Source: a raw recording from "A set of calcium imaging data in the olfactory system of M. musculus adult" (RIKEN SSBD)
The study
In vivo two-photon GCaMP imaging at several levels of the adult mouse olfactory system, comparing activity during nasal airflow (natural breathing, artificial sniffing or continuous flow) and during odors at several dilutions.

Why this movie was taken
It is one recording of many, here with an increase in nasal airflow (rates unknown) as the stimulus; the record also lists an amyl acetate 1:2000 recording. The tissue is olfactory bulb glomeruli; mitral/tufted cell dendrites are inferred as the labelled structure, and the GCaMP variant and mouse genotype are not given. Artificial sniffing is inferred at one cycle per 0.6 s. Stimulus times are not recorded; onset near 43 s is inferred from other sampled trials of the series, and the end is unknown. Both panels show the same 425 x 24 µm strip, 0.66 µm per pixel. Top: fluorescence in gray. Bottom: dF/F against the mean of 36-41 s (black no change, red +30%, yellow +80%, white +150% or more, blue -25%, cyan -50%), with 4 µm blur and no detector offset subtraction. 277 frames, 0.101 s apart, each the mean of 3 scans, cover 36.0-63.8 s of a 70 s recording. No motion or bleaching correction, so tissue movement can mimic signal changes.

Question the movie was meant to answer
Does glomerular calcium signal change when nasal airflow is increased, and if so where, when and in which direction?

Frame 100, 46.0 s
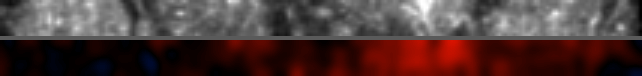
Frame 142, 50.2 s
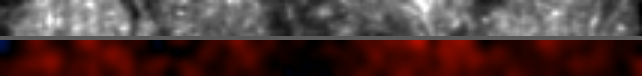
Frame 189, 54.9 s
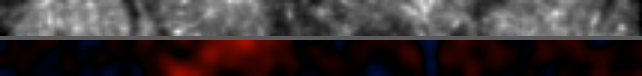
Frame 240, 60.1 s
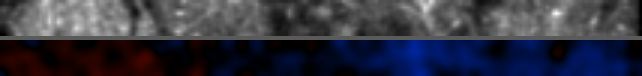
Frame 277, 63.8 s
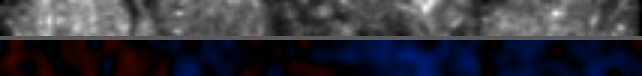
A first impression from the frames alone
The bright process is among the weakest sites of its glomerulus early on, then the only active site before the fall. Seen: in sampled frames at 44.7-50.2 s, a narrow stripe on or just beside the process shows a smaller fractional rise than the neuropil on both sides. At 54.9 s the stripe is slightly below baseline while the neuropil beyond it is slightly up. At 56.6 and 57.4 s the pattern reverses: the rise follows the slanted outline of the process while the surrounding neuropil is weak or at baseline. At 58.2 s the process is still above baseline beside neuropil already below it. Inference: one mitral/tufted dendrite may keep firing, or receive a different drive, after the shared glomerular input has waned, so cells of one glomerulus would separate in time. Established: sister mitral/tufted cells of one glomerulus can differ in activity and sniff timing. Alternatives are a high resting fluorescence that lowers dF/F on the process during the broad response, or a small sideways or focus shift at so sharp an edge. Resting brightness alone does not explain the reversal.

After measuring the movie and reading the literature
One fiber flares after its glomerulus quiets
In one recording, about 13 seconds after stronger airflow began to excite an odor-processing unit in a mouse's brain, a thin bright fiber brightened by about 30% for one second while the tissue around it was near its resting level; one nerve cell firing out of step is the likeliest reason, but this was seen only once.

Missing tests first: no second channel, no sparse label and no repeat airflow trial are available, so focus change, cell identity and repeatability remain open. What follows is one event in one movie.

Cells that share a glomerulus receive common sensory input, so a fiber that brightens alone is a hint that output cells have separated. At 57.1-58.15 s the core of the slanted process rises about 30% while the median column of its glomerulus rises 4%. It exceeds both flanks and the left branch in 10 of 10 frames. No other 1-s block (0 of 24) shows an equal excess, and it ranks first of 279 non-overlapping sites in that window.

Movement is the main technical worry. Pure in-plane shift fits poorly (12% with sharpening), column 144 does not fall, and adding local shift to the model leaves the excess at 3.8 SD. But a free fit with gain and sharpening explains 27-49% of the local change and removes about half to three quarters of the core change. Gain would also absorb genuine brightening, so this does not show an artefact; it does mean axial movement is not excluded. In the odor movie a different site reached a higher score at odor onset (4.1 against 3.2), so the score by itself is not proof.

The first description needs narrowing. The pulse at 56.4-56.8 s is shared with the left branch and neuropil. The early weakness of the core is partly resting brightness: col 141 is at the 12th percentile in dF/F but the 85th in absolute change. The stripe weak in both measures, col 144, is 4-6 um to the right and stays flat later. The two may be neighbouring fibers (inference). The separate left glomerulus is also active at that time.

My reading, at about 60%, is a burst in one mitral/tufted dendrite. That it kept firing is not supported: it was near baseline at 54.3-56.2 s. Whether airflow, a sniff or spontaneous firing caused it is untested; the peaks are uneven. I withdraw a small event I had named at 39.9 s, because 7 of 253 other windows match it.

Averaging of 3 scans and blur could soften but not easily create a 1-s, ridge-shaped rise seen in the gray panel; the excerpt hides other occurrences.

The source, probably Iwata et al. 2017 (inferred), could not be read. Nearest opened work shows sister tufted cells differing in timing during odor inhalation. What is left is one late single-trial event under increased airflow: worth repeating, not a new principle.

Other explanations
1. Axial focus change or local movement: about 15%. For: gain and sharpening terms absorb 51-76% of the core change (computed); slow dy drift of about -0.2 px. Against: flanks and column 144 do not fall; drift and local dx were similar without a pulse; best in-plane shift is only 0-0.1 px in x and 0-0.25 px in y. No second channel.
2. Passing dendrite of another glomerulus: about 15%. For: left glomerulus active at the same time. Against: residual correlation 0.20 outside and 0.32 inside the pulses; left glomerulus peak at 59.8 s has no counterpart. This would still be one dendrite, but not a sister.
3. Juxtaglomerular cell or glia: about 7%; genotype unknown, shape favours a dendrite.
4. Resting brightness: explains much of the early weakness of the core, not the late pulse.
Within the best explanation, sniff-driven firing versus a spontaneous burst is undecided: component at 1.67 Hz largest in this window (0.085), but peaks at about 56.7, 57.4 and 57.7-57.9 s are unevenly spaced.

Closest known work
Nearest: PMC6597857 (passages opened; Short and Wachowiak 2019). Artificial inhalation, GCaMP6f; sister superficial tufted cells of one glomerulus differ in onset, time to peak and duration; 9.5% of tufted and 0 of 89 mitral cells responded to clean-air inhalation. Same: cells of one glomerulus differ in time. Differs: odor, inhalation averages, somata. What is left as new is one single-trial, seconds-late brightening of a fiber during increased airflow.
PMC5890244 (passages opened; 2018): sister M72 mitral/tufted cells respond to odors with diverse timing; electrophysiology.
PMC8059884 (passages opened): glutamate input and mitral/tufted calcium correlate at glomerulus level; does not resolve single dendrites.
PMC6175855 (passages opened): optogenetic drive of one glomerulus, with neuropil and mitral cell recruitment differing.
PMC13116878 (passages opened): airflow contributes to basal glomerular activity; no dendrite-level result in passages read.

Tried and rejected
Pure sideways shift and clipping in the measured rows rejected as sufficient. Focus change not excluded. Carry-over from the left glomerulus: weak correlation. Sniff phase at 1.67 Hz: undecided. Withdrawn: the 39.9 s 'pre-airflow event' and the fold-selectivity ratio, whose denominator was near zero. Strict reversal at one site: not supported in column 144, partly brightness-related in 141-142. Projection and excerpting: each frame averages 3 scans, the file is an excerpt (36.0-63.8 of 70 s) and the color panel has 4 um blur. Blur widens the colored stripe; averaging can hide timing below 0.1 s and could mix brief movement; neither easily makes a 1-s rise confined to one ridge, which is visible in the unblurred gray panel. The excerpt hides whether such events occur before 36 or after 63.8 s.

